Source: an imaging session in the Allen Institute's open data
# VIP cells tire of a new picture in minutes, and a sideways glance partly revives them

A mouse sees eight photographs for the first time. In its primary visual cortex, a small population of inhibitory neurons, the VIP cells, responds strongly to them. Half an hour later the same photographs evoke about a sixth of that response.

Two things bring part of it back. One is absence: a picture that has been off the screen for over two minutes drives the cells about three times as hard as one seen moments ago. The other is the mouse's own eye. When it glances aside, so that a well-worn picture lands on a different part of the retina, the response nearly triples. These cells seem to report how little a picture has been seen lately, perhaps at that position on the retina. They did so in an animal that had all but stopped performing its task.

This account rests on 35 cells in one session from one mouse. Published results are attributed, and the mechanisms are proposals.

## The cells and the experiment

VIP cells are named for a peptide they make, vasoactive intestinal peptide. Other work has shown that they mainly inhibit other inhibitory neurons, especially somatostatin cells, which in turn restrain the dendrites of excitatory cells. VIP activity can therefore release a patch of cortex from inhibition. VIP cells receive local excitation, feedback from other cortical areas and acetylcholine signals linked to movement and arousal. They are also sensitive to experience: in the task used here, new pictures drive them, whereas long-familiar pictures suppress them (Garrett and colleagues, eLife, 2020). The present session catches the first hour of that passage from new to familiar.

The cells lay 175 micrometres deep, in upper layer 2/3, in an adult female mouse. A few faint ones may be branches of their neighbours. The cells carried the calcium indicator GCaMP6f and were imaged 31 times a second in the Allen Institute's Visual Behavior project. The mouse was head-fixed on a running disc. For an hour, a picture flashed for a quarter of a second every three-quarters of a second. Each picture repeated about 11 times, a run called a visit here, before another replaced it. Licking after a change earned water. Five minutes of grey screen came before and after, and ten showings of a 30-second film ended the session.

The mouse had been trained on other pictures. On this day it answered only 7 of 347 changes and ran for 90% of the hour, typically at 25 cm/s. Licking and reward therefore explain very little of what follows.

A "response" below is the brief rise in fluorescence after a flash, as a percentage of resting fluorescence, averaged over all cells unless one is singled out. Error bars and ± values are standard errors.

## The cells answer new pictures as a group

Flashes excited 34 of the 35 cells, with a rise that began within a tenth of a second and peaked at about 0.3 seconds. They still responded after full subtraction of the surrounding tissue's glow, which includes a little stray screen light. The population response ranged from 0.7% for the weakest picture to 9.2% for the strongest, and 28 cells preferred that same picture (24 without the glow). Such agreement would be expected if each cell pools many nearby excitatory neurons that view the same part of the screen.

Occasionally a flash was left out. With familiar pictures, VIP cells are known to ramp up through such gaps. Here the population showed no ramp on average across 183 omissions, as previously reported for new pictures. A slight rise of 1.1 ± 0.5% appeared in the last 20 minutes. It may be the start of the familiar pattern, but it is too weak to rely on.

## Each picture wears out separately

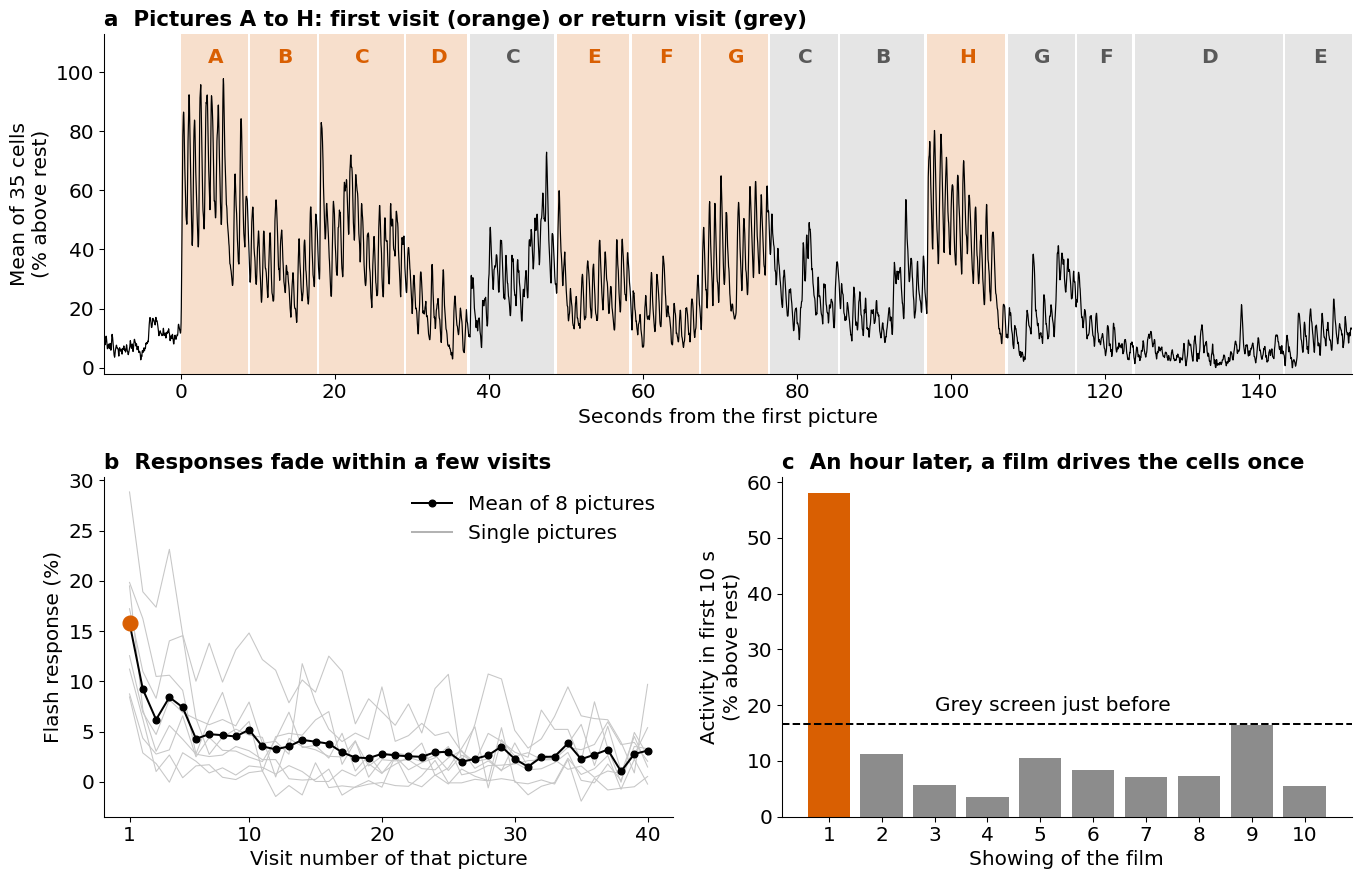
On a picture's first visit, the response averaged 15.8% per flash. It fell to 9.2% on the second visit, hovered between 6% and 9% on the next three and averaged 2.5% over the final half hour. About half of the eventual loss thus came by the second visit, after three to six seconds of actual viewing. All eight pictures and all 35 cells declined. The population's favourite picture, which was also the first shown, fell from 29% to 6%.

The decline followed each picture's own history. The last picture to be introduced, H in the figure, arrived after 97 seconds, just as a returning picture had sunk from 13% to 7%. The newcomer evoked 20%. Over the first ten minutes, the response tracked how often each picture had been shown, even allowing for elapsed time (correlation −0.46), partly because the least-shown pictures had also been away longest. Elapsed time added nothing once exposure was known (0.05).

The mouse was not growing drowsy. It ran at 18 cm/s during both the first visits and the final half hour, and its pupil grew slightly wider. The five free drops of water that open the task had ended before the last three pictures appeared. The focus drifted, but the decline was large both in cells that brightened (4.7-fold) and in cells that dimmed (7.6-fold).

Nor were the cells exhausted. At the end of the session, the first ten seconds of the film lifted them to 58% above rest. The same footage averaged 8% on the next nine showings, and 33 cells were most active on the first. The mouse had probably seen this film on earlier days, so a stimulus may not need to be wholly new to have this effect. The first showing also followed a long grey screen and came with faster running, which may have contributed.

Because the same cells stay responsive to one picture while ignoring another, the memory probably lies in their inputs. The excitatory neurons that carry a picture may adapt, or their synapses onto VIP cells may weaken with use. Field potentials in mouse visual cortex are known to shrink over seconds and minutes of repetition, in a way that needs NMDA receptors (Chaloner and Cooke, Frontiers in Cellular Neuroscience, 2022). VIP cells could be inheriting such a change.

## A change counts only if the picture has been away

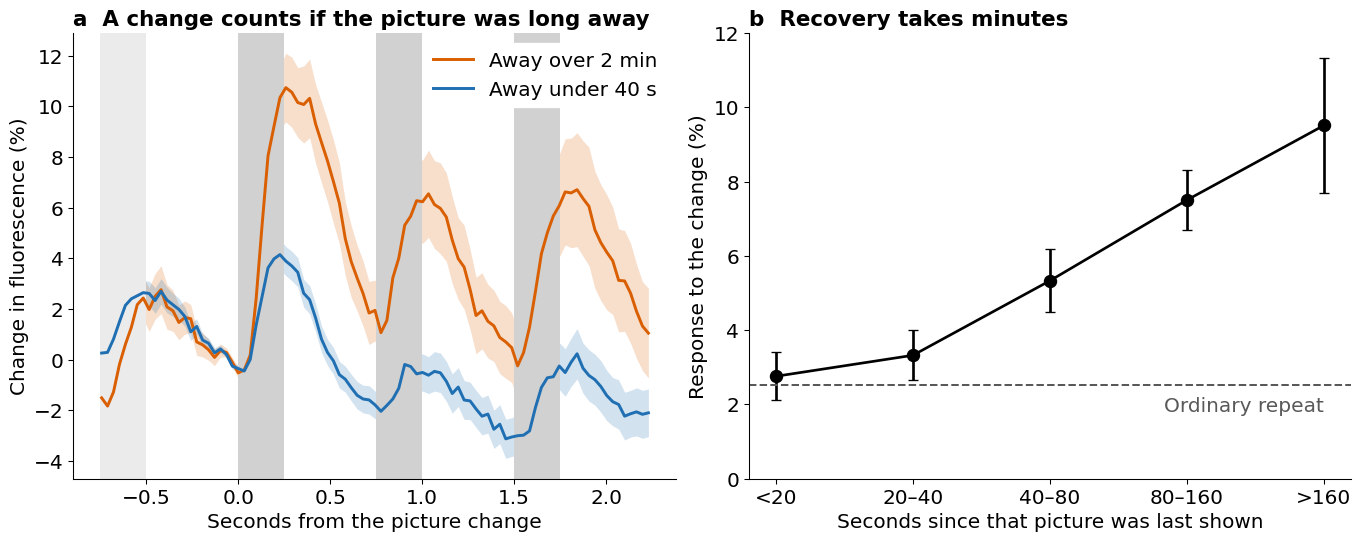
After the first ten minutes, the first flash of a changed picture evoked 5.4%, against 2.5% for an ordinary repeat. That looks like a change detector, but the average hides a strong dependence on the past.

When the incoming picture had been seen within the previous 40 seconds, the response was 3.0 ± 0.5%, hardly more than a repeat (113 changes). When it had been away for over two minutes, the response was 8.8 ± 1.1% (50 changes). In both cases one picture abruptly replaced another, and a lick would have earned the same reward. Recovery was graded over about two minutes; longer absences were too few to show where it levels off.

The link with absence held after allowing for picture identity, the preceding picture, visit number, running, pupil size and gaze (correlation 0.42 over 296 changes, or 0.24 for estimated firing). It had the same sign for all eight pictures and was individually reliable in 29 cells, or 20 without the surrounding glow. The pupil's dilation after a change did not reliably depend on absence, which argues against a general startle.

The circuit therefore holds a trace of several pictures at once, and each trace survives many flashes of other pictures. Slow recovery of picture-specific inputs would produce this without any explicit comparison between one flash and the next. The session cannot say whether time itself erases the trace or the intervening pictures do.

A faster process seems to run alongside. The flash after an omission evoked 5.1%, so one missing flash restored more than a half-minute filled with other pictures. Lingering calcium exaggerates that figure, but estimated firing also rose by half. A brief fatigue shared by all pictures would account for it.

## A glance aside makes an old picture effective again

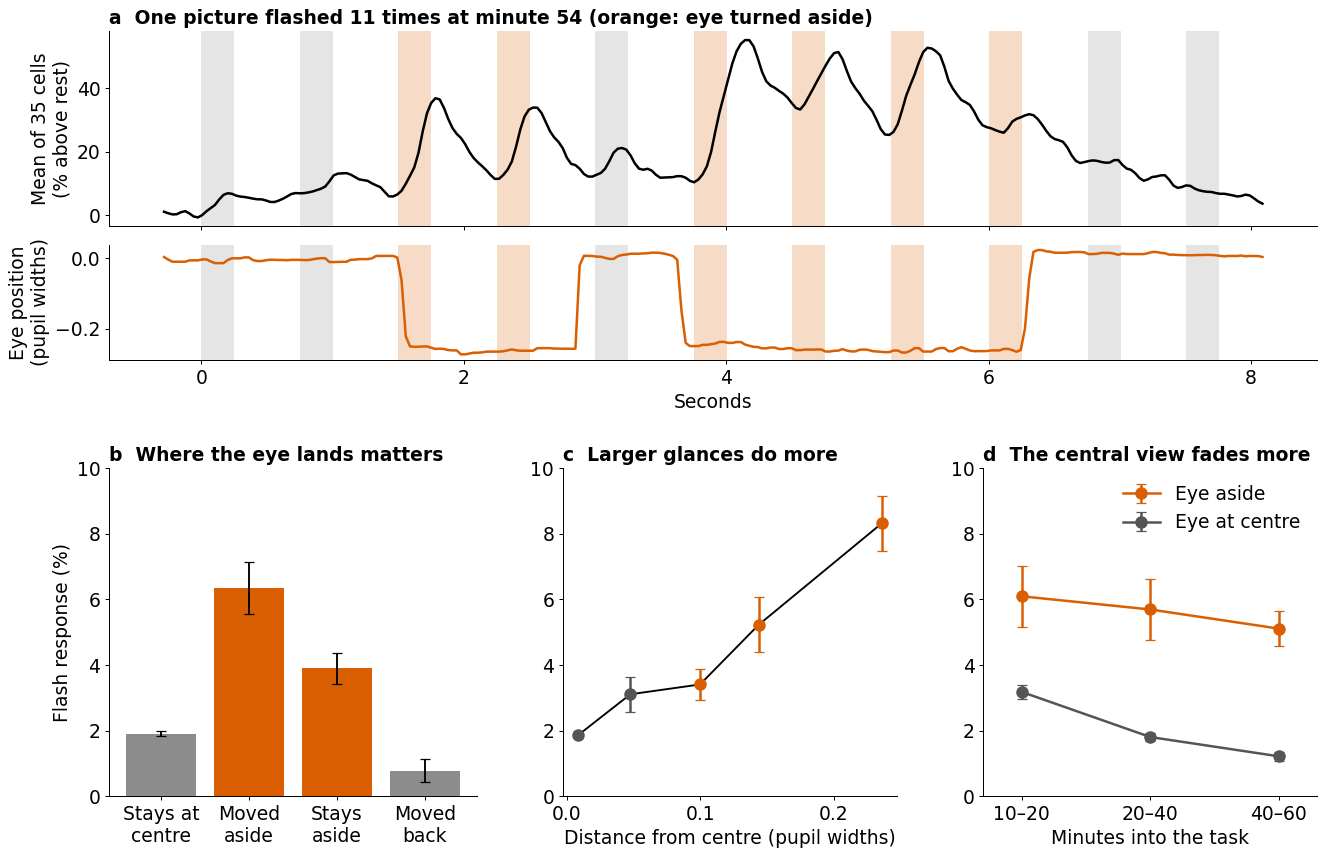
The eye rested near one central position for 78% of the hour. It also made about 390 horizontal excursions, typically lasting a second and shifting the pupil by about a seventh of its width. Most of the mouse's experience of each picture was therefore gained from one direction of gaze.

After the first ten minutes, repeated flashes evoked 1.9% with the eye at the centre and 5.3% with the eye aside (2,601 and 389 flashes). The top panel shows a particularly clear case. The increase appeared for all eight pictures and was reliable in nearly all cells, about 30 even without the surrounding glow. It appeared for glances in both directions (6.3% and 5.0%), although the first went with slightly faster running and the second with sharp slowing. Pupil size was unchanged, and the difference persisted when the brain was at its steadiest under the microscope.

Eye movements themselves are known to drive visual cortex, through a signal from the thalamic pulvinar (Miura and Scanziani, Nature, 2022). That is unlikely to be the main cause here, because the outcome depended on where the eye landed. The first flash after a move away from the centre evoked 6.3%. Further flashes with the eye held there evoked 3.9%. The first flash after an equally large move back evoked only 0.8%, and estimated firing returned to its usual level.

The cells also needed something to look at. They gave no response on the 19 occasions when a flash was omitted during a glance, and 74 outward movements on the grey screen changed activity by just 0.4 ± 1.1%. Some movement signal may remain, since 14 return movements in one direction on the grey screen were followed by a rise of 6 ± 3%.

Larger glances did more. Flashes evoked 3.4% with the eye a tenth of a pupil width from the centre, and 8.3% at about a quarter. Sideways views also held up better over the hour. Between minutes 10–20 and 40–60, the heavily used central view fell from 3.2% to 1.2%, while sideways views did not reliably decline (6.1% and 5.1%). Familiarity may thus be tied partly to position on the retina. A shifted picture would recruit a partly fresh set of excitatory neurons whose influence has not yet worn down.

The session cannot show that each view wears out separately. The least-seen views were the most effective, but they were also the largest glances, and rarity added nothing reliable once glance size and running were allowed for. Glances might simply bring more effective parts of each picture into view. Counting exposures per eye position predicted 43% of flash-to-flash variance, this rival 42%, and ignoring gaze 37%. The gaze effect is firm, but its explanation by retinal familiarity is a hypothesis. Shifting a worn picture on the screen would test it.

## Running keeps worn pictures effective

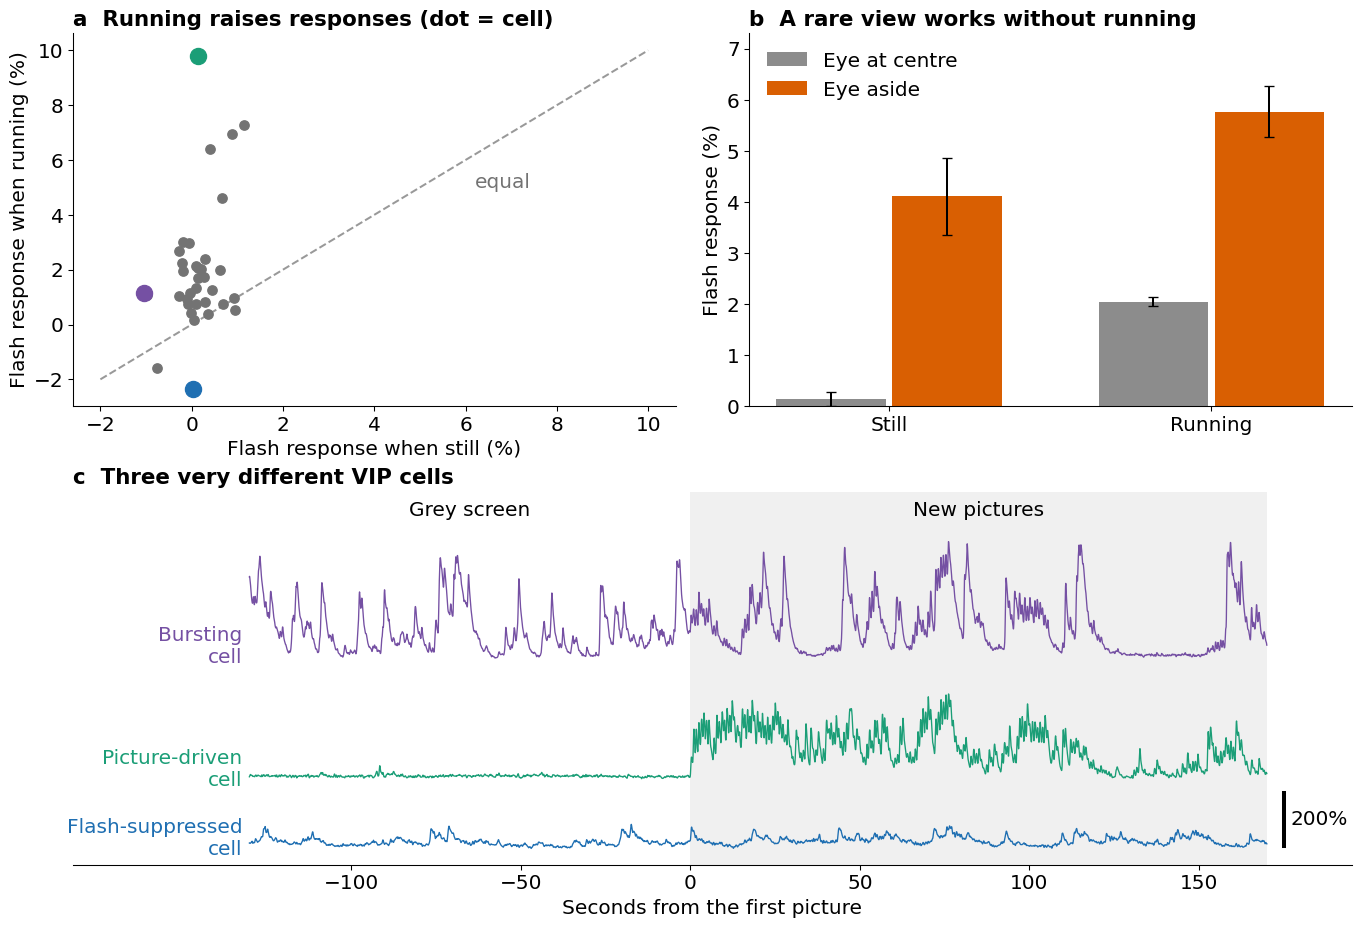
With the eye at the centre, well-repeated pictures evoked 2.0% while the mouse ran and 0.1% while it stood still. Running reliably increased the flash response in 17 cells and raised overall activity in 31. The response grew with speed, from 1.4% at 10–20 cm/s to 2.5% above 28 cm/s, and fluctuations in pupil size added nothing once speed was known. The still condition rests on only 184 flashes from about 20 pauses, mostly late in the session, but the contrast held within the last 20 minutes alone.

Stillness did not shut the cells off. With the eye aside they responded at 4.1% in the still mouse and 5.8% in the running mouse. That understates the effect of running, because the still mouse made larger glances and had often only just stopped. After more than a second of stillness, sideways views evoked 2.4 ± 0.8% and the central view nothing. A plausible mechanism is that acetylcholine released during running brings VIP cells closer to firing. A weakened input then needs that help, while a stronger one can succeed without it.

On the grey screen, running had more mixed effects. Fifteen cells became more active and four less so. The population rose with running before the task (from 7% to 12% above rest) but not after it (16% and 17%). Running is thus no uniform switch for these cells. Other work has also found that its effects on cortical interneurons depend on what is on the screen (Dipoppa and colleagues, Neuron, 2018).

## Three cells show how varied the class is

The bottom panel above shows three cells meeting the new pictures.

One cell produced enormous slow bursts, 296 in all, typically lasting three seconds and peaking near 290% above rest. It spent a quarter of the session at more than double its resting brightness, whereas no other cell spent more than 8%. It needed no stimulus. It burst about seven times a minute on the opening grey screen, four times a minute during the pictures and about once a minute during the film. Some VIP cells are known to burst intrinsically, though far more briefly, and calcium alone cannot identify the cause here.

A second cell was almost purely picture-driven. It averaged under 4% above rest on the opening grey screen, whether or not the mouse ran, then 140% over the 107 seconds in which the eight pictures were introduced. Later, with the eye at the centre, its response to worn pictures depended entirely on running (9.8% against 0.1%). In this neuron, running seemed to open a visual input without itself being a source of drive.

The third was the only cell whose average response was a dip, and it dipped only during running. Flashes of two pictures in particular lowered its fluorescence, by 4.8% and 3.3%. Yet it rose so strongly in the gaps that it was more active during those two pictures than during the others (25% against 17% above rest). Inhibition during the flash, followed by a rebound or delayed excitation, could produce this. The timing resembles that of VIP cells viewing long-familiar pictures, but this cell did not ramp through omissions.

## The same partnerships appear without pictures

The grey screen did not silence the population. Average activity was 11% above rest before the task and 17% after it, compared with 12% during the last half hour of pictures. Once the pictures were worn, they shaped the timing of VIP activity without lifting its average above that on a blank screen.

Cells fluctuated together on the grey screen, with a mean pairwise correlation of 0.23 beyond what running and pupil size explained, or 0.15 without the surrounding glow. Pairs that were close partners there also varied together from flash to flash during the task. The two patterns of partnership correlated at 0.53 (0.44 without the glow), and no shuffle of cell identities exceeded 0.37. Partnership had less to do with shared picture preference (0.27). It was stronger between near neighbours, but the match held among distant pairs too, so branches of a single neuron are unlikely to explain it. Common input or electrical coupling could maintain such groups.

## What the circuit may be doing

In this mouse, the VIP response to a picture depended on how often it had been shown, how long ago, where the eye was pointing and whether the animal was running. One simple arrangement would cover most of this. Each VIP cell pools many position-specific excitatory inputs, which weaken with use and partly recover over minutes, and running helps the weakened inputs to make the cell fire.

If VIP cells release their neighbours from inhibition, as other work indicates, this arrangement would briefly favour whatever a patch of cortex has not recently seen, and perhaps help it to be learned. That last step is a guess, because neither somatostatin nor excitatory cells were recorded. The session does show that the label "novel" covers very different states. These cells had lost most of their response within the first ten minutes of the first day.

